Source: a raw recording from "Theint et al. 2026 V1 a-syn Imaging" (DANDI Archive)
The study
Lewy body dementias involve alpha-synuclein aggregates in cortical neurons and impaired visual perception. The authors inject primary visual cortex (V1) of Thy1-jRGECO1a mice with alpha-synuclein pre-formed fibrils, which seed aggregates, or a control solution, and image the awake mice through a cranial window over the following months.

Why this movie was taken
It is one of many recordings, collected to compare spontaneous and visually evoked activity between groups and over time. This one is spontaneous activity in front of a black screen, 6 months after injection, in the upper layers of V1 of an awake head-fixed mouse; the file does not say which injection it had. Two-photon imaging of jRGECO1a, a red calcium indicator that brightens in neurons and their processes when they fire; it does not report aggregates. Left: fluorescence. Right: same field, rise above each pixel's 30th percentile in the clip, 0% black to +73% white, smoothed; faint flickering grain is photon noise. A 59.6 s excerpt, 150 frames 0.4 s apart, each averaging 4 raw frames (10 Hz); 1.1 µm per pixel. Frames are rigidly aligned, but motion in depth remains and bleaching is uncorrected. No stimulus times. The excerpt was not chosen for its content and may be uneventful.

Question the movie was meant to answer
How much spontaneous activity do cells and processes in this field show, where and when, and is any of it shared across the field?

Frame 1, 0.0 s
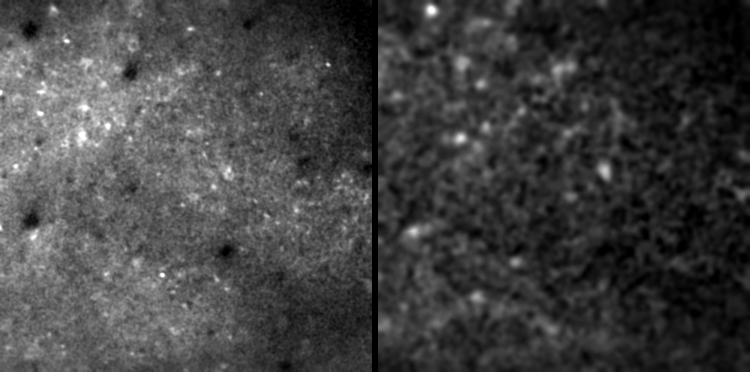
The tissue is a sheet of upper visual cortex about 0.4 mm wide in an awake mouse, made up mostly of fine dendrites and axons woven into neuropil. In Thy1 lines the indicator sits mainly in excitatory pyramidal cells, so the diffuse glow probably combines local processes with apical tufts rising from deeper neurons. The round dark gaps are probably blood vessels crossing the plane, which hold no indicator. When a neuron fires, calcium enters through voltage-gated channels and binds jRGECO1a, which brightens quickly; in Thy1-jRGECO1a mice the signal in V1 halves within about 0.11–0.18 s once firing stops (PMC6181368). With only a black screen in view, any firing must come from recurrent cortical input, thalamus or arousal signals. The experiment asks whether seeded alpha-synuclein alters that drive, but this mouse's injection is unknown and aggregates are invisible here.

At this moment the network is probably in a shared active phase: the neuropil stands about 11% above its baseline over most of the field, more on the side with the brighter baseline, and more than a dozen compact spots rise well above it. The spots could be small somata or dendrites cut across. Several bright puncta in the raw fluorescence have no matching rise, so they mark steady structures rather than current firing; jRGECO1a is known to build up in lysosomes in these mice (PMC6181368), which could explain some of them.

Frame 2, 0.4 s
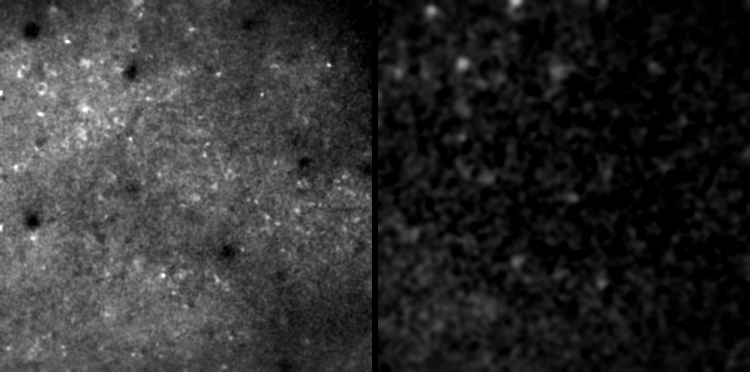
The network falls quiet within 0.4 s. The raised neuropil drops from about 11% to 3% above its baseline across the field, and most compact signals in the upper and middle field fade strongly or vanish, while one near the upper edge of the brighter region persists and another stands out at the top border. With jRGECO1a in this line losing half its signal in under 0.2 s after firing stops (PMC6181368), calcium clearance alone could account for nearly all of a fall this fast. The structures that stay bright have therefore probably kept firing.

A joint fall over the whole field fits a shared input coming to an end. However, fine structure in the raw fluorescence also differs slightly between the two moments: a ring-shaped profile in the brighter region, probably a soma with an indicator-poor nucleus, is a little clearer. A small shift in depth may therefore contribute, and two frames cannot separate it from activity.

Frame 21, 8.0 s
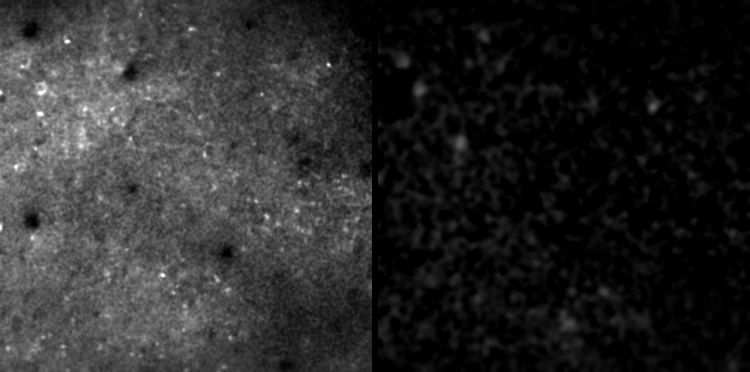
The network drops to its floor at 1.2 s, stays mostly quiet, then passes through one shared episode at 4.0–4.4 s and a weaker, more regional one at 7.6 s. The dip at 1.2 s has much the same relative size in tissue and vessel gaps, so a general brightness change may exaggerate it. At 4.0 s the neuropil jumps within 0.4 s to about 8% above baseline, most strongly on the side away from its brightest baseline. Compact far-side structures, probably somata or thick dendrites, brighten with it; at 4.4 s a soma in the brighter-baseline region and another beside the upper vessel peak in turn, and by 4.8 s the neuropil is back near its floor. A common recurrent, thalamic or arousal-related drive could raise calcium in many fine processes while bringing only some cells to strong firing, a little apart in time. Fine landmarks stay in place, so activity is likelier than tissue movement.

Between 6.4 and 7.2 s a single lower-field structure, probably a soma, lights up against nearly silent neuropil, peaking at 6.8 s, so cells also signal independently. At 7.6 s the neuropil on the brighter-baseline side rises again with four or more compact cells, while the far side hardly changes. By 8.0 s this too is mostly over.

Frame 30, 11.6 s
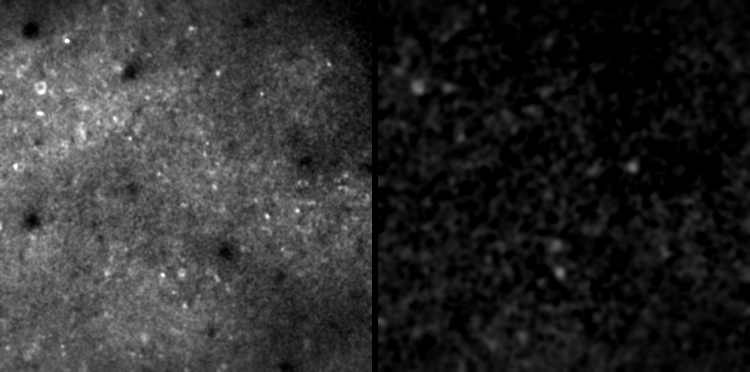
A few cells fire in a loose, staggered cluster from 8.8 to 10.8 s on a weak neuropil rise, about half the size of the 4.0 s episode. The soma beside the lower vessel on the brighter-baseline side is already rising at 8.8 s, peaks at 9.2 s, dips at 9.6 s, peaks again at 10.0 s and fades through 10.4 s. With an indicator this fast, two peaks mean two bursts rather than one slow decay. A second soma, next to the upper vessel, is active from 9.2 s and strongest at 9.6–10.0 s, so the two may share some drive without firing in lockstep. Another cell in the upper mid-field flashes at 10.0 s.

The ring-shaped soma joins late: its outline is weak at 9.6 s, then it becomes the strongest signal at 10.8 s together with another cell in the brighter-baseline region, and falls back by 11.2 s. Its brief, several-fold brightening suggests a burst. Fine landmarks across the field also begin to change from about 10.4 s and stay changed, so the brain has probably settled at a slightly different depth, which could make this soma clearer. Activity is sparse again at 11.6 s.

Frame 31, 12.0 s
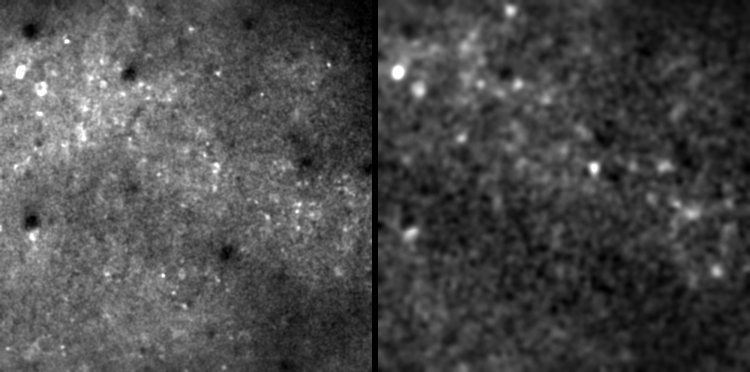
A strong shared episode begins abruptly, the largest so far. Within 0.4 s the neuropil rises over the whole field, to about 15% above baseline, most strongly in a band running from the brighter-baseline side past the upper vessel to the far side, and about half as much below it. Several compact structures far exceed it: a probable soma near the ring-shaped cell goes from indistinct to the brightest signal present, while others light up beside the lower vessel, in the mid-field and in a far-side cluster. Near-simultaneous onset hundreds of micrometres apart suggests a common drive, recurrent, thalamic or arousal-related, that brings only some cells to strong firing. In other work V1 neuropil signals are likewise coherent over long distances and more reliable than neighbouring somata (PMC5519560).

The ring-shaped soma brightens together with the neuropil, as expected if it fires in the same episode. The brain had already settled at its new depth before this onset, and steady puncta change little across it, while the vessel gaps rise much less than the tissue. Movement or a general brightness change therefore explains little of the rise, which probably reflects largely calcium entry.

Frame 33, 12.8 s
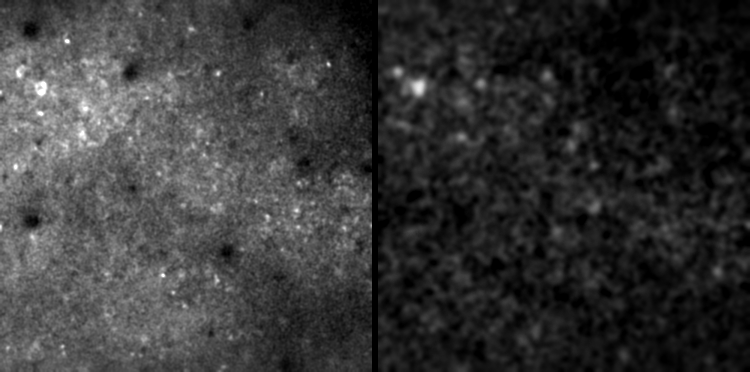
The shared episode declines in steps rather than stopping at once. The neuropil falls to about two thirds of its peak at 12.4 s and is still at nearly half at 12.8 s, well above its floor. Given how quickly jRGECO1a decays in this line, neuropil that stays raised for 0.8 s means input that continues, more weakly, rather than leftover signal from one volley. The brightest soma near the ring-shaped cell loses about a third of its signal in each 0.4 s step and keeps a clear remnant, so it too probably goes on firing at a lower rate. The structure beside the lower vessel on the brighter-baseline side stays strong at 12.4 s and then drops sharply by 12.8 s, as expected when firing stops and calcium is cleared, while a mid-field spot is present only at 12.4 s.

The ring-shaped soma dims slightly at 12.4 s, then becomes the strongest signal at 12.8 s. Its neighbours fade at that moment and steady landmarks hold, so renewed firing is the likelier reading, although its outline can also change with depth.

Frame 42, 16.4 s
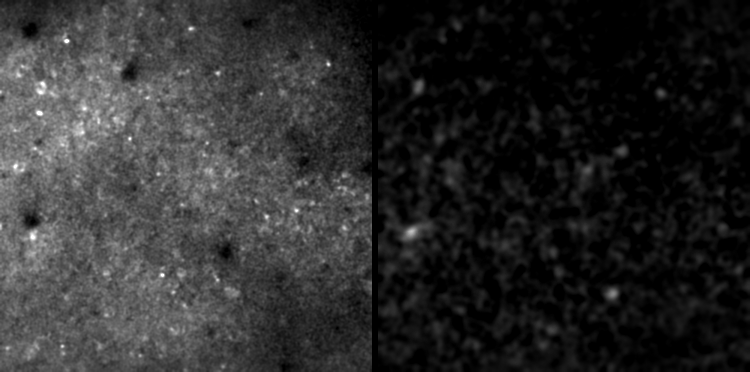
The shared drive rebounds before cells fall into a staggered sequence. At 13.2 s the neuropil climbs again to about two thirds of its 12.0 s peak, and three cells on the brighter-baseline side fire with it: the ring-shaped soma, the probable soma beside it and a structure farther in. All three stay strong to 13.6 s as the neuropil falls; by 14.0 s the two neighbours have weakened while the ring-shaped soma is still near its maximum. This looks like a local group sharing input, with each cell stopping in its own time.

At 14.4 s the soma beside the lower vessel becomes the strongest signal. It holds through 14.8 s and is dimmer from 15.2 s to 16.4 s; with an indicator that decays in a fraction of a second, this means sustained firing. A structure at the lower border peaks at 15.2 s, and far-side structures flash at 15.6 s, one still strong at 16.0 s and weak at 16.4 s. The ring-shaped soma dims at 15.2 s and is bright again at 15.6 s although the neuropil hardly changes, so it fires in separate bursts. By 16.4 s the neuropil is low and activity sparse.

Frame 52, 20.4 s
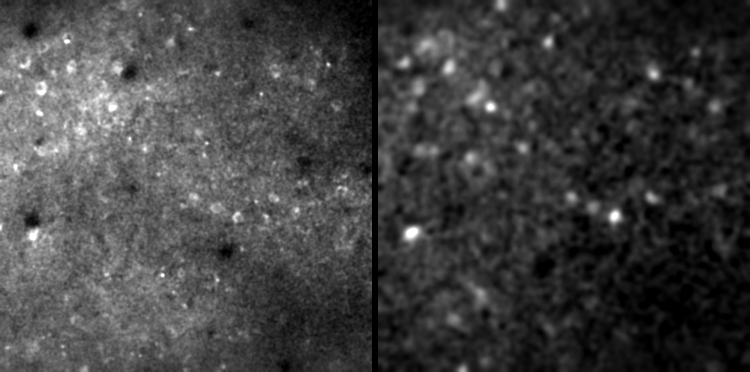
Near-silence gives way to the most widespread cell activity so far. At 16.8 s the lower-field structure that fired alone at 6.8 s signals weakly again, and at 17.2 and 17.6 s the neuropil sits at its floor with almost no cell standing out. At 18.0 and 18.4 s the soma beside the lower vessel fires strongly and almost alone, then falls by more than half at 18.8 s, which fits a cell-specific burst and calcium clearance. The ring-shaped soma follows weakly at 19.6 s.

Between 19.6 and 20.4 s the neuropil rises to about 11% above baseline, most on the brighter-baseline side, and dozens of compact structures emerge there and along a mid-to-far-side row. Many are rings in the raw fluorescence, as expected of somata with indicator-poor nuclei. They do not appear in one jump: a third already stand out at 20.0 s and most of them at 20.4 s. A recruitment that builds over two or three frames favours a shared drive gathering many pyramidal cells. Fine landmarks also change a little, so a small depth shift, perhaps from body movement with arousal, may help bring some cells into view. The vessel-side soma fires again with this episode.

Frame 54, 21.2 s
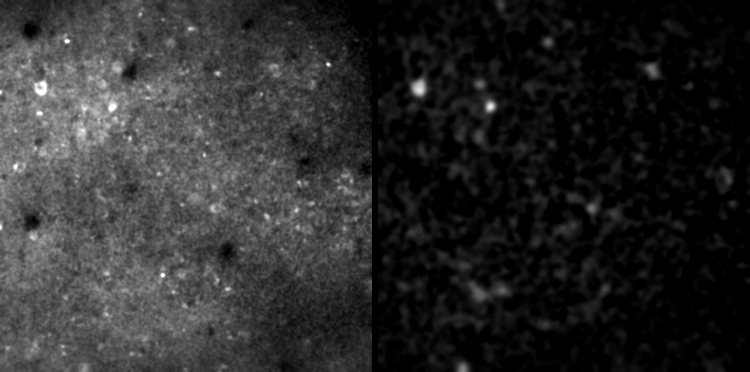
The widespread activity dies away over about a second, each cell on its own course. By 20.8 s the neuropil has dimmed, but most ring-like somata keep their signal: on average they retain nearly nine tenths of their height above the neuropil. At 21.2 s, with the neuropil close to its floor, they still keep about two fifths, and a quarter of them stand out. In the mid-field row the strongest signal passes from one cell to its neighbour, and the soma beside the lower vessel is already declining.

A graded fall with cells peaking at different moments is what a recruited population should do as firing stops and calcium is cleared. Tissue slipping back in depth would more easily switch many outlines off together, so most of these cells probably fired, though a small shift may have sharpened the loss of some outlines.

Two structures outlast the rest. The compact one below the upper vessel peaks at 20.8 s and stays strong, and the ring-shaped soma is as bright at 21.2 s as before. Since jRGECO1a decays quickly in these mice, both have probably kept firing beyond the shared episode.

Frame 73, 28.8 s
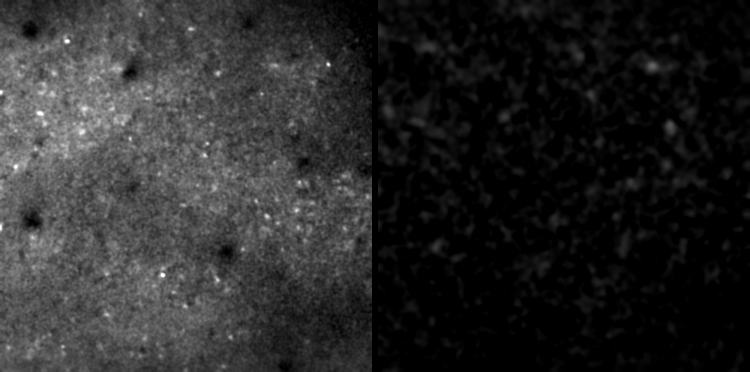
The network settles into its longest quiet stretch so far, broken by a chain of isolated cells. The ring-shaped soma and the structure below the upper vessel lose most of their signal at 21.6 s, as expected once firing stops. At 22.4 s the soma beside the lower vessel fires moderately on a weak neuropil rise and fades at 22.8 s. At 23.6 s the neuropil is again slightly raised with no matching group of active cells, so any shared drive is too weak to recruit them.

Other cells then signal one at a time: a structure at the far border around 23.2 s, one in the brighter-baseline region at 25.2 s, and, at 26.0 and 26.4 s, the same lower-field structure that fired alone at 6.8 s, seen in both views. At 26.8 s an upper mid-field cell becomes the strongest signal while the ring-shaped soma brightens moderately, on hardly any neuropil rise. Such solitary bursts point to cell-specific input or intrinsic excitability. By 28.8 s activity is near its floor; the ring-shaped soma's outline remains faintly present with no rise, which shows it simply is not firing.

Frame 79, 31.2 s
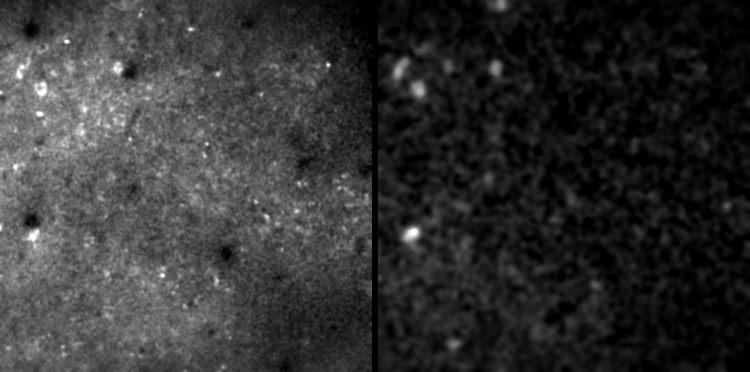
A local group of cells breaks the quiet before a new shared rise begins. From 29.2 to 29.6 s activity stays sparse, though one soma on the brighter-baseline side is already climbing. At 30.0 s several neighbouring ring-like somata there emerge on a weak neuropil rise. By 30.8 s the neuropil is at its floor, yet four of them remain, so they do not simply follow it. Signal strength also passes between neighbours: the one strongest at 30.4 s has faded by 31.2 s, while two others, the ring-shaped soma and the one beside it, reach their brightest. This suggests local or cell-specific input passing among cells that share connections or drive.

At 31.2 s the soma beside the lower vessel jumps from baseline to the strongest signal within 0.4 s, joined by one beside the upper vessel and another at the top border, while the neuropil rises to about 5% above baseline, most on the brighter-baseline side. A common input has probably started to recruit them. Steady landmarks stay in place across this step, so movement in depth is an unlikely cause.

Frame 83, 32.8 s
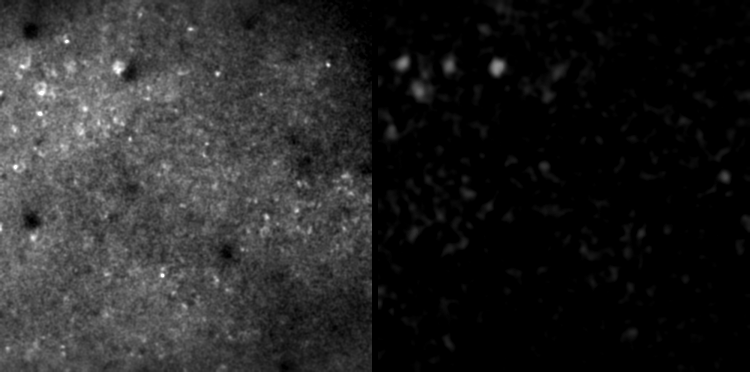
The shared rise that began at 31.2 s reaches full strength and then ends within a second, while individual cells switch off at their own pace. At 31.6 s the neuropil stands about 11% above baseline across the whole field, twice its level one frame earlier, and a dozen compact cells exceed it, led by the soma beside the lower vessel and the ring-shaped soma. It remains raised at 32.0 s with new compact mid-field signals, is nearly gone at 32.4 s and at its floor at 32.8 s. The strongest cells fired while the neuropil was still building, so they may be the most sensitive to the common drive.

The lower vessel-side soma stays strong at 31.6 s, weakens at 32.0 s and is nearly gone by 32.4 s, as expected when a burst ends and calcium is cleared. The ring-shaped soma declines more slowly. The soma beside the upper vessel instead peaks at 32.4 s as the neuropil falls and is still clear at 32.8 s, so its firing continues beyond the shared rise. Two neighbours in the brighter-baseline region also stand out at 32.8 s against dark neuropil, probably on local input.

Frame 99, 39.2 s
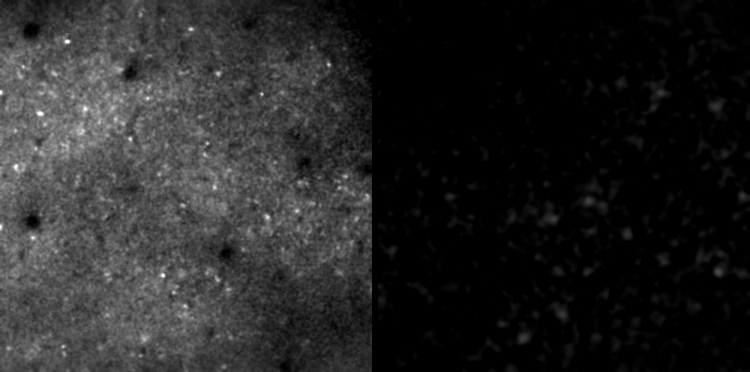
The network carries weak, diffuse neuropil rises that recruit few cells, then goes quiet. By 34.0 s the neuropil is mildly raised almost everywhere, about 3%, yet the somata that stood out at 32.8 s, including the one beside the upper vessel, have lost their signal, so their activity does not follow this rise. At 34.8 s only the far and lower neuropil stays raised, and the lower-field structure seen firing alone before brightens again briefly.

After a field-wide low at 35.2 s, activity starts from the other side: at 35.6 s the neuropil rises abruptly in the far half, with little change near the brightest baseline, and a far-side cell becomes by far the strongest signal. By 36.0 s the rise, about 5–6%, has evened out over the field and it lasts to 36.8 s. Different single cells stand out in turn, one near the top border and the soma beside the ring-shaped cell at 36.4 s. The diffuse rise may reflect axonal or dendritic input with little local somatic firing, arriving first on the far side; its lasting 1.2 s implies continued input. By 37.2 s it is gone, and from 38.0 to 39.2 s activity is near its floor.

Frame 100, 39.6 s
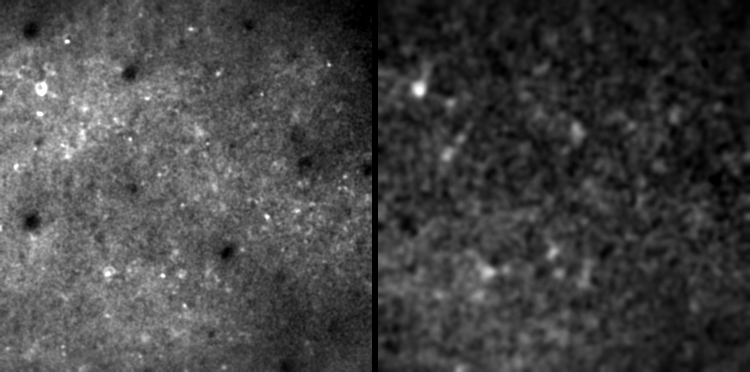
The quiet ends within 0.4 s: the neuropil rises from its floor to about 12% above baseline across the whole field, most strongly in the lower field on the brighter-baseline side, and a few scattered cells far exceed it. The strongest is the ring-shaped soma in the brighter-baseline region. Smaller signals appear nearby, beside the mid-field vessel and in a lower-field group that includes another ring-like soma. This resembles the 12.0 s onset and is almost as large, so another abrupt shared drive is likely, with many fine processes raised weakly and only some cells recruited strongly.

The tissue also seems to have moved. Fine landmarks change in the same direction as they did after 10.4 s, and ring outlines hard to see at 39.2 s appear in the raw fluorescence. A small depth shift therefore probably helped bring some somata into view and may have added to the neuropil change. The ring-shaped soma was faintly in plane before and now brightens several-fold with the neuropil, so real firing is the better reading there. An arousal-linked movement could explain both the shift and the drive, but behaviour is not visible here.

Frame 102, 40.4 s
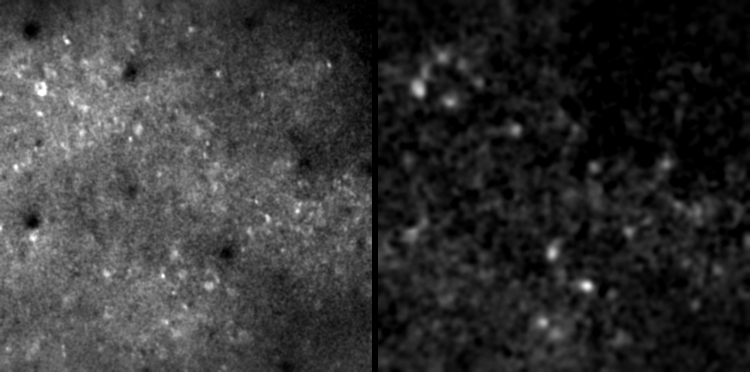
The shared rise breaks up into staggered activity of individual cells. The neuropil has begun to fall by 40.0 s and is near its floor by 40.4 s on the upper far side, while the lower field stays moderately raised. Two compact structures flanking the mid-field vessel, probably somata, were already rising at 39.6 s, reach their peak at 40.0 s and remain clear at 40.4 s. Their peak after that of the diffuse rise suggests delayed recruitment by recurrent input, or longer firing on the same drive.

Other cells follow their own course: the ring-shaped soma is at its brightest at 40.0 s and only then dims, while the lower-field ring-like soma fades, as calcium clearance would predict. The soma beside the lower vessel rises moderately at 40.0 s and holds, and at 40.4 s a new mid-field structure appears.

An oblique lower-field segment, probably a dendrite, lights up at 40.0 s and becomes two spots by 40.4 s. The depth change that came with the onset persists through these frames instead of reversing, so the turnover among cells now is more likely activity than fresh movement.

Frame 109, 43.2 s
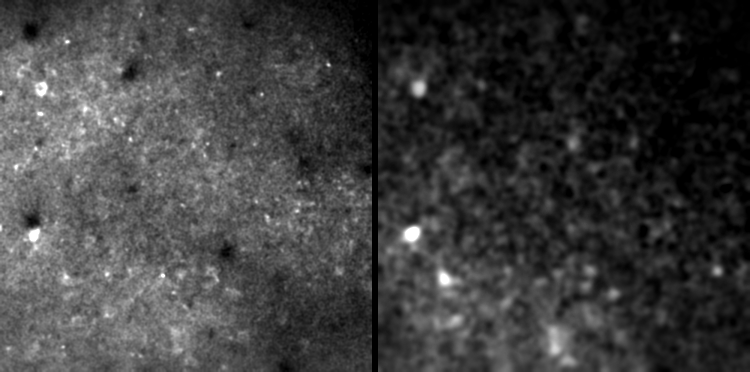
Activity passes between distant cells on a second field-wide rise, eases, then returns in the lower field. By 40.8 s the mid-field pair has lost most of its signal as the ring-shaped soma strengthens again. At 41.2 and 41.6 s the neuropil climbs back to about 9% above baseline across the field. Three far-side structures, one a ring-like soma, stand out strongly at 41.2 s and are still visible at 41.6 s, when two neighbours in the brighter-baseline region become strong. This order suggests a common drive that different cells answer at different moments. By 42.4 s only remnants remain, as expected when firing stops and calcium is cleared.

After a lull at 42.4–42.8 s, with a few weak cells and the neuropil slightly raised, the soma beside the lower vessel jumps to the strongest signal by 43.2 s, with a compact structure below it almost as bright. The neuropil also rises, above 20% in the lower field on the brighter-baseline side but hardly at all at the upper far side, suggesting regional rather than uniform drive. The ring-shaped soma brightens too. Steady landmarks hold across this step, so these increases probably reflect firing.

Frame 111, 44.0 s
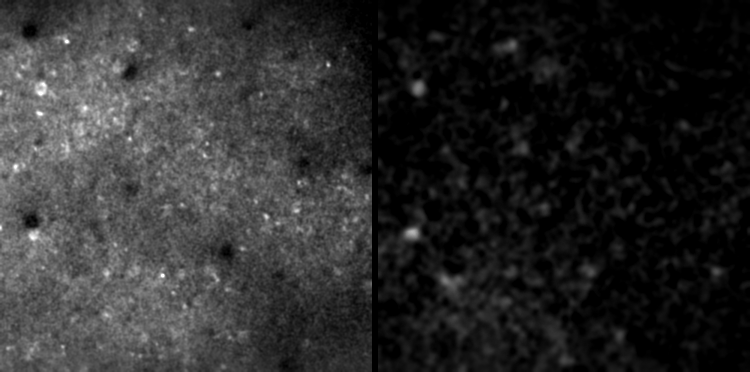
The regional episode in the lower field winds down in two steps. By 43.6 s the diffuse lower-field patch has already weakened, while the soma beside the lower vessel and the compact structure below it stay strong. That structure now has a short sideways extension, so it may be a soma with a proximal dendrite, or a dendrite running through the plane. Since jRGECO1a loses half its signal in under 0.2 s in these mice (PMC6181368), cells that hold their brightness beyond the regional rise have probably kept firing.

By 44.0 s the neuropil is near its floor across the field. The vessel-side soma has dropped to roughly half its earlier signal, and the structure below to a dim smear, about a third of what it was. Both falls are what calcium clearance would give as firing slows or stops. The vessel gap looks rounder only because the cell at its edge has dimmed; steady landmarks elsewhere have not changed, so movement in depth need not be involved.

The ring-shaped soma dims along with the neuropil while its outline stays clear, so it remained in plane and its fall reflects less calcium. That favours real firing around 43.2–43.6 s.

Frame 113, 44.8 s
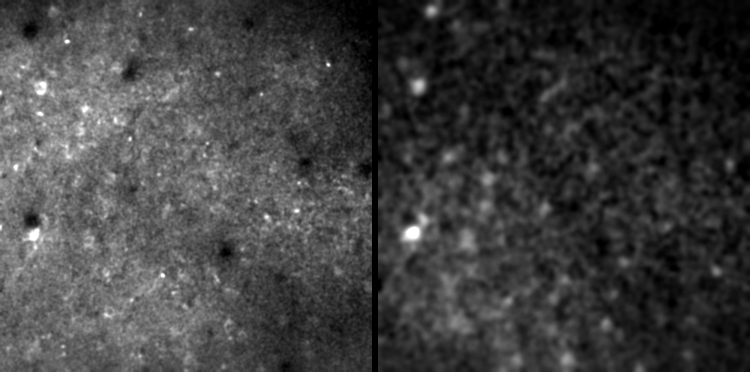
The network goes from a lull into another abrupt rise, strongest in the lower field on the brighter-baseline side. At 44.4 s the soma beside the lower vessel has faded to a third of its earlier signal, while the ring-shaped soma stays bright. By 44.8 s the neuropil has risen to about 10% above baseline over most of the field, roughly twice that in the lower near region and only half at the upper far side. The vessel-side soma is by far the strongest signal, as bright as in its 43.2 s burst, and a compact structure reappears at the top border, with another at the lower vessel's edge. Other spots rise only weakly, so a shared drive recruits few cells strongly. Coming 1.6 s after the previous episode in the same region, this may be the same local circuit driven a second time.

Thin oblique segments, probably dendrites, also emerge in the upper mid-field and lower field, as expected if calcium enters processes as well as somata. The glow of the vessel-side soma and its neighbour spreads over the vessel's margin and changes how its gap looks, but landmarks elsewhere hold, so there is no sign that the tissue moved and a renewed burst is the likelier cause.

